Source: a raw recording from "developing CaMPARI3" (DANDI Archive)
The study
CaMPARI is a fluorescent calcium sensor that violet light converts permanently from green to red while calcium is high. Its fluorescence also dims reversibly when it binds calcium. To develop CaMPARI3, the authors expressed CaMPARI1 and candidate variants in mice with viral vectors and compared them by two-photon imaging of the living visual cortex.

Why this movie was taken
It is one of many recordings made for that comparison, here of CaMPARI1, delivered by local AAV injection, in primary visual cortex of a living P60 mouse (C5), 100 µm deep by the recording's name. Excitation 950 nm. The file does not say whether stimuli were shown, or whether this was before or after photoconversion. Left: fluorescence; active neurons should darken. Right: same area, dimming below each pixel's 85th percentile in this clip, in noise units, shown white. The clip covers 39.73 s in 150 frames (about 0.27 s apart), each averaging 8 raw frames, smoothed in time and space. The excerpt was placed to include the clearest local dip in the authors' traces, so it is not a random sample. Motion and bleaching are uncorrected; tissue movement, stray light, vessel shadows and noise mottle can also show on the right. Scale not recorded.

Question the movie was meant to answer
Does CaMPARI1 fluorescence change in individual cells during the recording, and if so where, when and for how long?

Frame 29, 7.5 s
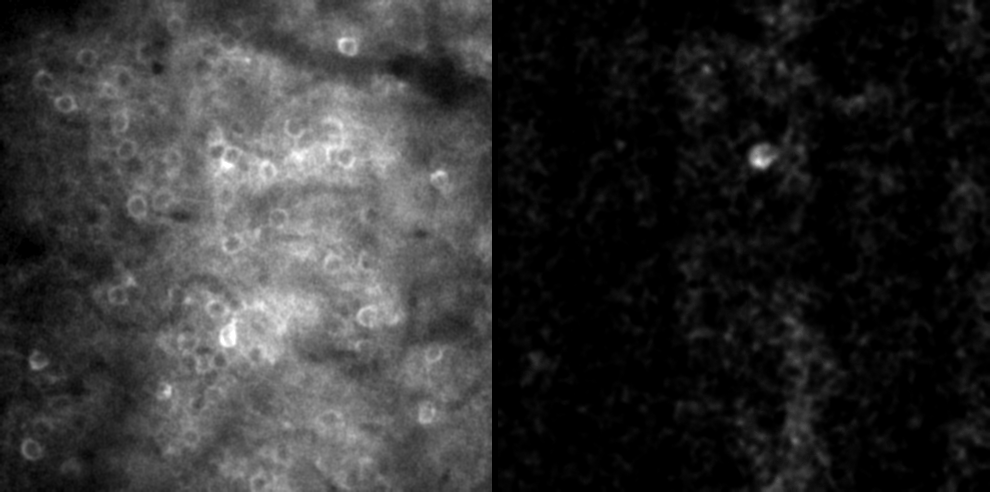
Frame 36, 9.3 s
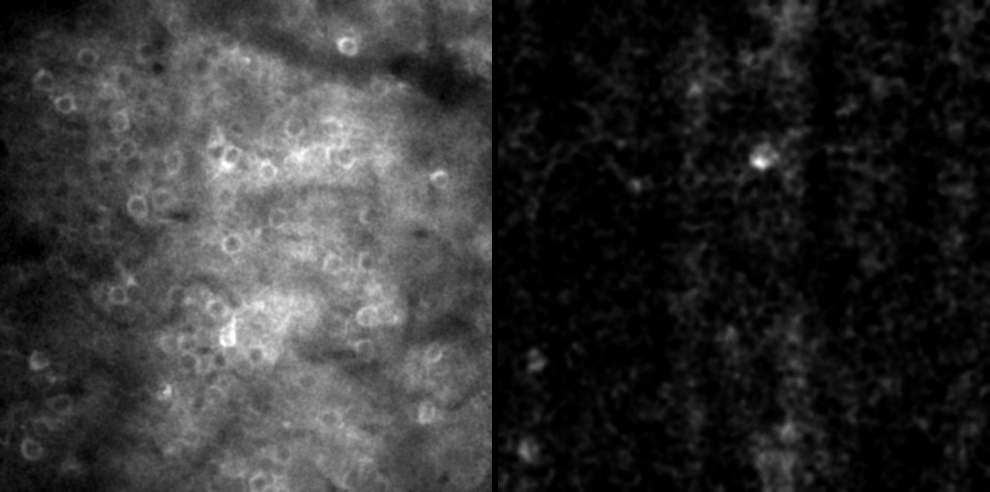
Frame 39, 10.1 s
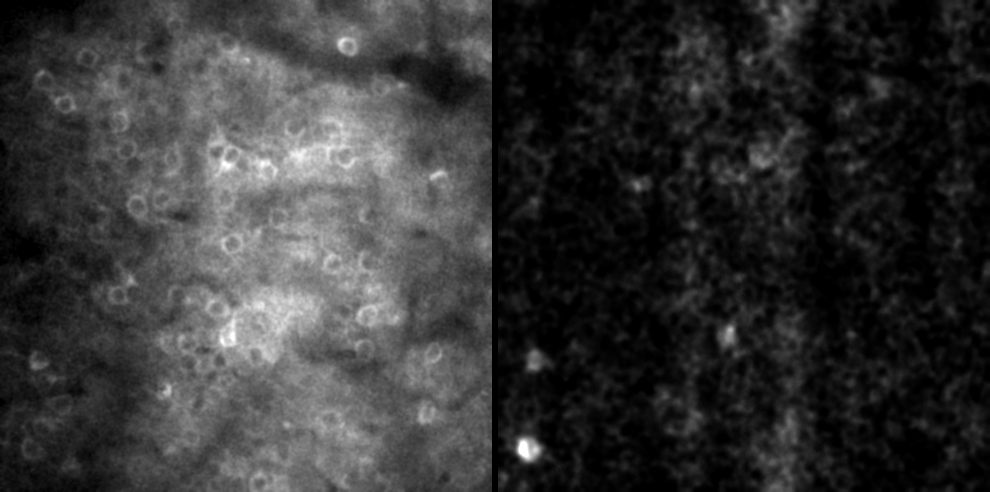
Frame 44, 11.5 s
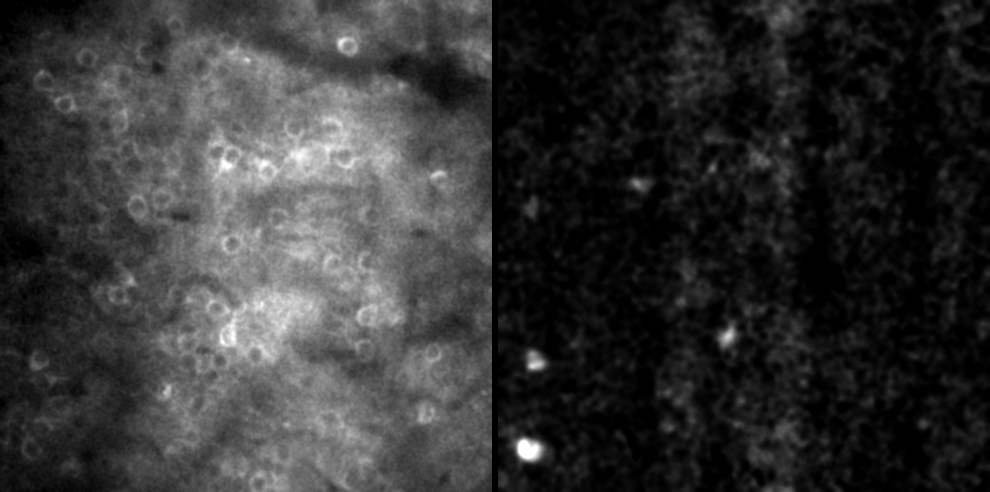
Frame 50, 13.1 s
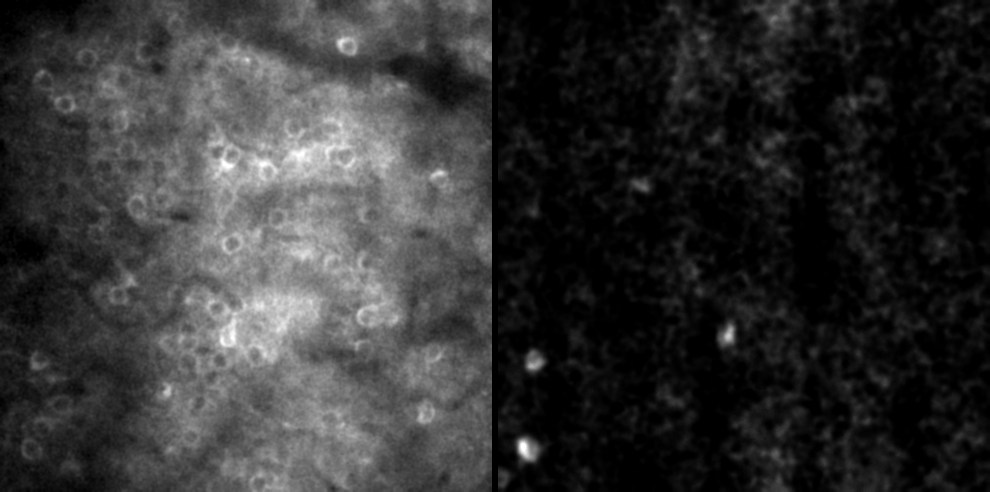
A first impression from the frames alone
The vertical dim bands drift steadily sideways together, crossing cells in turn. Seen: the notes treat the vertical haze as broad patches that ignore cells, but across the sheets the central band moves steadily leftward. It lies just right of the upper-cluster neuron near 9 s, over that site near 14-16 s, in line with the brightest soma near 24-27 s, and well left of it by 34-39 s. A second band further right appears to move the same way at a similar rate from about 25 s to the end. By eye the speed is somewhat under 1% of field width per second. Inference: a straight, full-height, constant-speed band suits a slow beat between the line scan and a periodic change in light, laser power or gain better than a tissue process. It matters for the readout because the lingering mottle at the upper-cluster site near 14-16 s and the brightest soma's prolonged dimming near 23-27 s coincide with band passage, so part of those signals may be instrumental.

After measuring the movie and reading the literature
Drifting dark bands come from the microscope
In all six movies opened, faint straight vertical bands slide steadily across the picture, changing brightness by up to about 2% either way in the clearest movie, which points to the microscope and not the brain and can distort small cell signals.

What could not be tested comes first. There was no shutter-closed or non-expressing recording and no raw frames, so the physical source of the bands is inferred.

CaMPARI1 neurons report calcium by getting darker, so anything else that darkens the picture can pass for activity. The first reader noticed vertical dim bands sliding sideways. They are real. Averaging each column of the fluorescence panel against time gives straight parallel stripes through the whole clip. They move left at 3.85 px/s, repeat every 264 px, swing 3.7% peak to peak and account for 65% of column-profile variance. There is a whole train of dark and bright bands, not two.

They do not behave like biology. Every row band carries them at the same phase. In the main movie dark and bright pixels change by the same fraction, as a change in excitation or detector gain would do; two other movies fit less cleanly (0.64/1.15 and 0.81/1.07). The tissue moved 0.1 px or less. Drifting bands appear in 6 of 6 movies. The five full-field ones share a wavelength of 262-265 px, while the other four drift rightward at 46-61 px/s, including one from the same subject id. A wavelength fixed in image pixels, with a changing speed, belongs to the microscope.

The waveform inverts on a half-period shift in 6 of 6 movies (r -0.90 to -0.99), as a square-wave clock's edges would. Untilted bands that slip at well under 1 Hz need a source nearly locked to the line rate. The reader's slow beat is therefore right in outline. A free-running source is less likely, since it needs parts-per-million agreement and shows neither mirrored stripes nor chirp, but scan mode is not recorded. A drifting optical fringe remains possible.

The bands matter for weak signals. With whole-field brightness divided out, removing the band halves the dimming at both sites the reader named: upper cluster at 14-16 s, -4.7% to -2.4%; brightest soma at 22-27 s, -3.6% to -1.8%. Shifted sham bands do not. Four of four clear events stand, from -10% to -25% after correction. Correction can also deepen a dip: the brightest soma at 36.5-39.7 s goes from -4.2% to -4.9%. Whole-field flicker of 6.8% is larger than the bands.

The record does not mention the bands and no CaMPARI3 paper was found. The nearest opened paper, PMC11147734, describes scanner drift and clock beats as positional jitter. PMC9871923, a closely matching study, corrects motion and bleaching; no band correction appears in the passages read. This is a quality-control note on an instrumental artefact.

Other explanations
1. Optical fringe fixed to scan angle and drifting thermally (about 22%). For: single drift direction, phase linear in x, gain-like effect. Against: fringes should be near-sinusoidal, yet the waveform is odd-harmonic in 6 of 6 movies, and exactly parallel to columns.
2. Free-running light, power or gain ripple beating with the line rate, as the reader proposed (about 18%). For: roughly constant speed, straightness. Against: it needs parts-per-million agreement in 6 of 6 movies. If the scan is bidirectional, mirrored stripes are expected and are absent. In a dewarped sinusoidal scan using 50-90% of the sweep, phase should bend by 0.05-0.29 cycle; the bend seen is about 0.03. Scan mode and dewarping are not recorded, so neither objection is final.
3. Additive stray light or pickup (about 3%). Against: amplitude scales with brightness in the main movie. The lower dark-pixel gain in two other movies also goes against purely additive light, which would raise it.
4. Tissue motion (under 1%): shift 0.1 px or less, main movie only.
5. Cortical or vascular wave (about 1%): would not keep one pixel wavelength across animals and reverse direction.
6. Our projection, averaging or excerpting (under 1%). Contrast is fixed, the left panel has no percentile step, and smoothing cannot make travelling bands. Slow drift is not an alias of 8-frame averaging: extra steps of a fraction of a cycle per raw frame would tilt the bands by at least 1/8 cycle top to bottom, and about 0.02-0.03 is seen. Averaging and smoothing do weaken faster bands. Excerpting on dips cannot make them, but their prevalence outside the clips is unknown.

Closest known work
Nearest opened: PMC11147734 (passages). Resonant scanners drift in frequency, and unsynchronised line and sampling clocks give a non-zero beat. Same: slow clock slip causes scan artefacts. Different: it describes positional jitter, not brightness bands.

PMC9871923 (opened, Methods): CaMPARI1 versus CaMPARI2 in mouse V1, same settings (950 nm, 512x512, 30 frames/s, galvo/resonant Bergamo II). It corrects motion and bleaching; no band correction appears in the passages read. That this is the same microscope is inference.

PMC10650797 (search abstract only, not opened): vertical periodic stripes from electro-mechanical interference in infrared line arrays. Same kind of pattern, different instrument.

Further searches found no report of these bands. What is left as new is only a quality note on these recordings.

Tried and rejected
Row tilt and mirrored stripes were looked for and not found. A mirror-symmetry test of the waveform was inconclusive (r 0.956; 8% of phase-randomised nulls as high) and is not used. The first V15 fit (56 px) was a poor local optimum, replaced by a grid search. The single-velocity search in a check was unreliable for the faster movies. Top/bottom-half correlation was 0.64 in the main movie but -0.07 to 0.30 in the others before folding, where slow tissue-scale patches dominate. In a check the dimmest pixels had lower relative slope (0.50-0.62), consistent with a pedestal of about 40-85 raw units. Odd and even rows cannot be separated after 1-px smoothing. Whole-field brightness changes (6.8% peak to peak) are larger than the bands; their cause was not pursued.

